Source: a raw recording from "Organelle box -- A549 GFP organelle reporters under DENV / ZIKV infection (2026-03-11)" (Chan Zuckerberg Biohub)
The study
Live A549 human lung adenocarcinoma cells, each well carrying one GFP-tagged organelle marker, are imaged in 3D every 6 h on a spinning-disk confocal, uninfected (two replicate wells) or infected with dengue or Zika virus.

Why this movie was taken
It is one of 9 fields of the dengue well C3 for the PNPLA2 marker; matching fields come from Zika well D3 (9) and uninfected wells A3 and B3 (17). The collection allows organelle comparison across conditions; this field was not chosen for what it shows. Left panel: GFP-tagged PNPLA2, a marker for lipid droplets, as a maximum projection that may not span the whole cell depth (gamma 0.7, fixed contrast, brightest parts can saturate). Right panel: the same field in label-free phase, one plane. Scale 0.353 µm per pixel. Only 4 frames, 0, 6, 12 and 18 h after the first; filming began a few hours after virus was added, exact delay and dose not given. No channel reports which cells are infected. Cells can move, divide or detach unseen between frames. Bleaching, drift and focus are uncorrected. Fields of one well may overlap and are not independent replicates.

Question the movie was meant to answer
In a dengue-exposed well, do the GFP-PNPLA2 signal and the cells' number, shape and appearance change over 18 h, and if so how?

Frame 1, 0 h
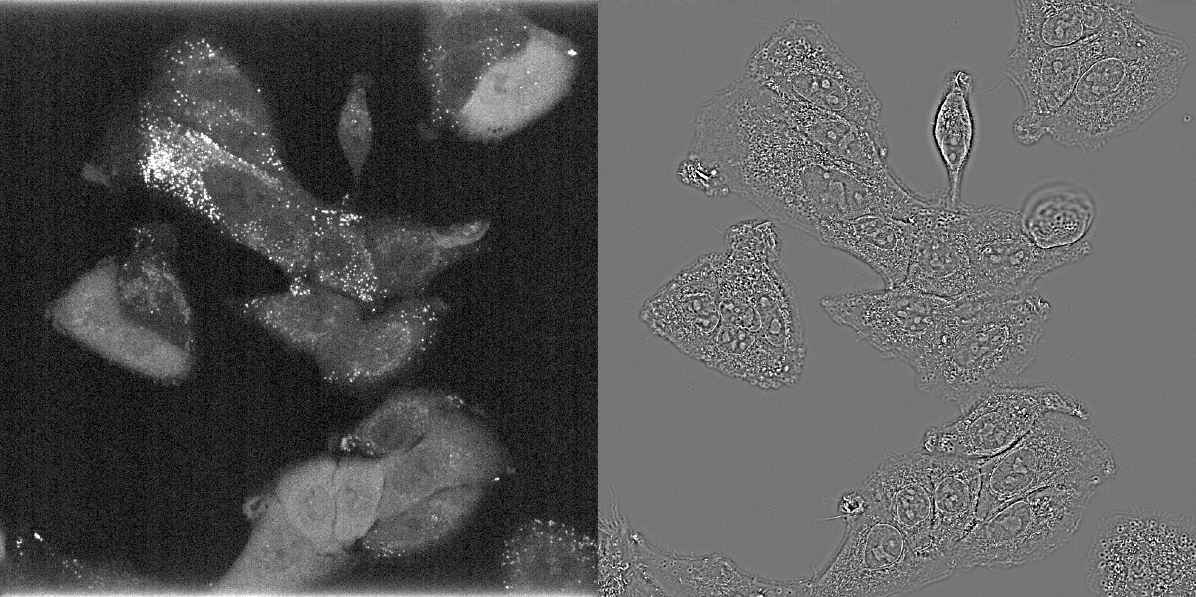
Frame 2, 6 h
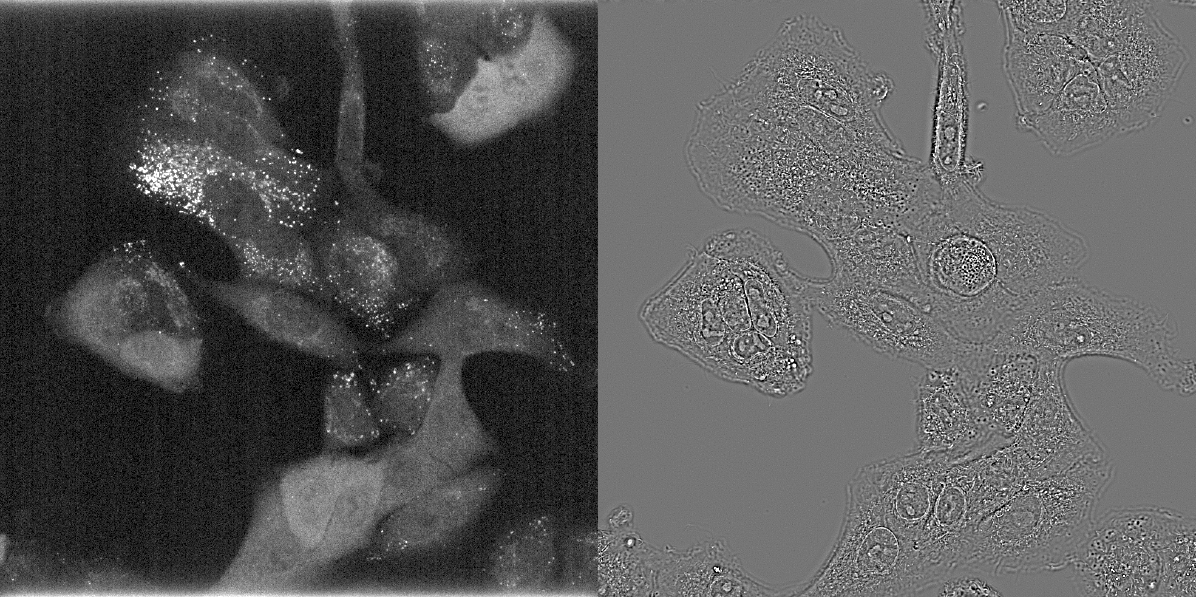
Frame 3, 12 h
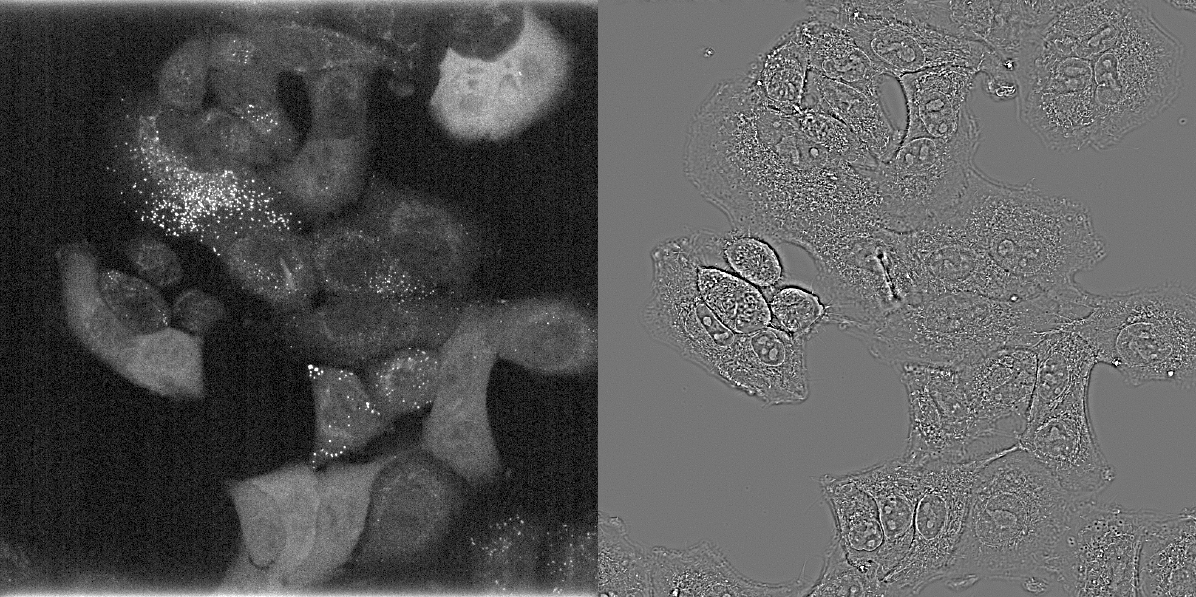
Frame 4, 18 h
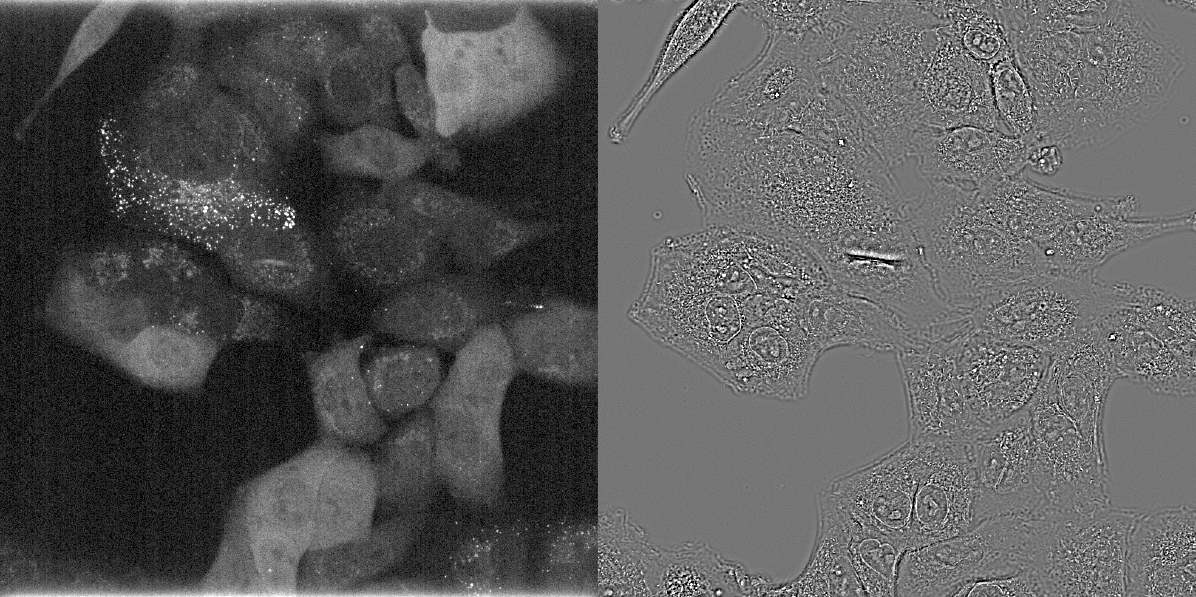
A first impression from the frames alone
Long PNPLA2-enriched bar persists 6 h in a flat cell and changes orientation. Frames: a bar about 20 µm long is strong in phase at 12 and 18 h, with a matching raised PNPLA2 line and a nucleus-like shadow beside it. It keeps its length but turns by roughly 60°. It looks smooth and continuous, unlike a row of droplet puncta. Known: mitotic cells usually round and chromosomes exclude cytosolic proteins, so a metaphase plate fits poorly. Inference: a membrane fold (perhaps against the nucleus or an engulfed neighbour), or a rigid rod, crystal or inclusion. A fold would raise the projected signal by thickness alone, so specific PNPLA2 recruitment is unproven. It could also be two different structures.

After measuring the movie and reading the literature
One straight bar lingers inside a cell
In one flat cell of a dengue-exposed well, a straight bar about 17-19 µm long is seen at two time points 6 h apart, at different angles and with a fainter green glow along part of it, but the images cannot tell whether it is one object, a lodged fibre or crystal, or a membrane fold.

The tests that would identify this structure, a z-stack, a cytosolic or membrane control, a DNA dye and shorter intervals, cannot be run on these files. What follows concerns one cell, in two of four frames.

That flat A549 cell, in a dengue-exposed well, carries a straight bar beside its nucleus at 12 and 18 h. None is seen there at 0 or 6 h, though phase shows only one plane. In phase the bar has two free ends and spans about 17 µm, then 19 µm. A smooth green ridge accompanies it, about 14 µm long both times, so it covers only part of the phase bar. The axis differs by 72° in GFP, about 64° in phase. The first reader's description holds, except that "keeps its length" and "turns" assume that two pictures 6 h apart show one object. The 13% difference in phase length and the narrower ridge at 18 h count mildly against that.

The green crest is 90-99 units against flanks of 34-54, with gamma undone, well above local noise. That does not make it a PNPLA2 finding. Between 0.1 and 1% of random in-cell lines are as strong, a comparison that favours the bar; those viewed were cell edges, puncta or processes. A ridge detector alone missed it. The GFP image is a maximum projection, so extra cytoplasm or membrane, another depth, or autofluorescence could give the same line. The projection cannot make the phase bar, which ranked second among isolated lines in 24 frames at 18 h but only about fortieth at 12 h.

None of five other fields shows a comparable bar: two dengue, one Zika, two uninfected. One dengue field has a short, faint phase line without a green line. A single cell cannot show or exclude an effect of virus, and no channel says whether it was infected.

By inference, the leading guess is a stiff rod or blade, such as debris or a crystal (about 40%). A fold at the cell surface or nuclear edge is nearly as likely (about 35%). Straightness and blunt ends favour a rod; the position against the nucleus, changing width and partial glow allow a fold. At 18 h the bar passes the nucleus-like oval on both sides, which argues against a crease confined to the nucleus. A metaphase plate fits poorly.

No paper comes with the record, and searches found none. The nearest opened result is a GFP-labelled protein crystal in mammalian cells; persistent nuclear wrinkles and cholesterol crystals on model droplets are also known. What remains new is one unexplained bar.

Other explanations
1. Membrane or nuclear-edge fold, about 35%. FOR: lies against the nucleus-like dark oval; nuclear wrinkles occur in epithelial cells and persist when crowded; a fold raises projected signal without recruitment; changing width and length suit it. AGAINST: at 18 h the bar runs past the oval on both sides and lies at its lower edge; unusually straight. In an uninfected field two close-packed nuclei give a thin line with no GFP ridge.
2. Two unrelated structures at the two times, about 12%. FOR: only two frames; length and width differ somewhat. AGAINST: same cell position, similar GFP length.
3. Crystal or inclusion that truly recruits PNPLA2, about 5%. FOR: smooth ridge, about 1.8 times its flanks at 12 h and 2.0-2.7 times at 18 h (inferred). AGAINST: GFP covers only part of the bar; no control channel; path length unknown.
4. Metaphase plate, about 3%. AGAINST: flat cell, nucleus-like oval beside the bar, GFP raised rather than excluded, present 6 h apart. No DNA channel tests it.
5. Contact line between sister cells, about 1%. AGAINST: both ends free; equal GFP on the two flanks at 12 h.
Something else, about 4%.

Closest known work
Nearest: PMC4674680 (opened): GFP-Inka1 co-crystallises with PAK4 inside mammalian cells, crystals up to 50 µm, followed by time-lapse. Same: a long rod in a living cell. Differs: both proteins deliberately expressed, GFP-Inka1 is a crystal component; no PNPLA2.
PMC13650492 (opened): live nuclear wrinkles in epithelial cells, reversible when sparse, longer-lasting when crowded. Differs: seen with lamin, in MCF10A and RPE1; the passages read describe no isolated straight bar.
PMC11714234 (opened): cholesterol crystals on model lipid droplets as plates, sheets or needles; cites long intracellular rods. Differs: reconstituted, no PNPLA2.
PMC8042924 (opened, passages only): Rac1-driven dorsal ruffles, called transient. Differs: induced.
PMC9243388 and PMC11507850 (not opened; abstracts): reviews of nuclear invaginations and membrane ruffles.
Left as new: only this single unexplained bar with partial GFP-PNPLA2 signal; no new mechanism.

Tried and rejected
Pure frame or display artefact: unlikely, since the bar appears in both channels, at different angles, while surrounding cells change normally. Projection: the GFP maximum projection could create the raised line from thickness alone, or stack signal from another depth over the single-plane phase bar; not excluded. It cannot create the phase bar; phase reconstruction could sharpen or double its fringes. GFP ridge as a unique signal: rejected. GFP-ridge detector alone: dominated by bright puncta, and did not list the bar in its top 22, a failed detection. First random-line run printed nothing and was repeated smaller. Phase lines in DENV_6 and Zika fields at 12 h: no GFP ridge, taken as processes or borders by eye. Corotation with the nucleus: oval too indistinct to measure. Channel offset: inconclusive.

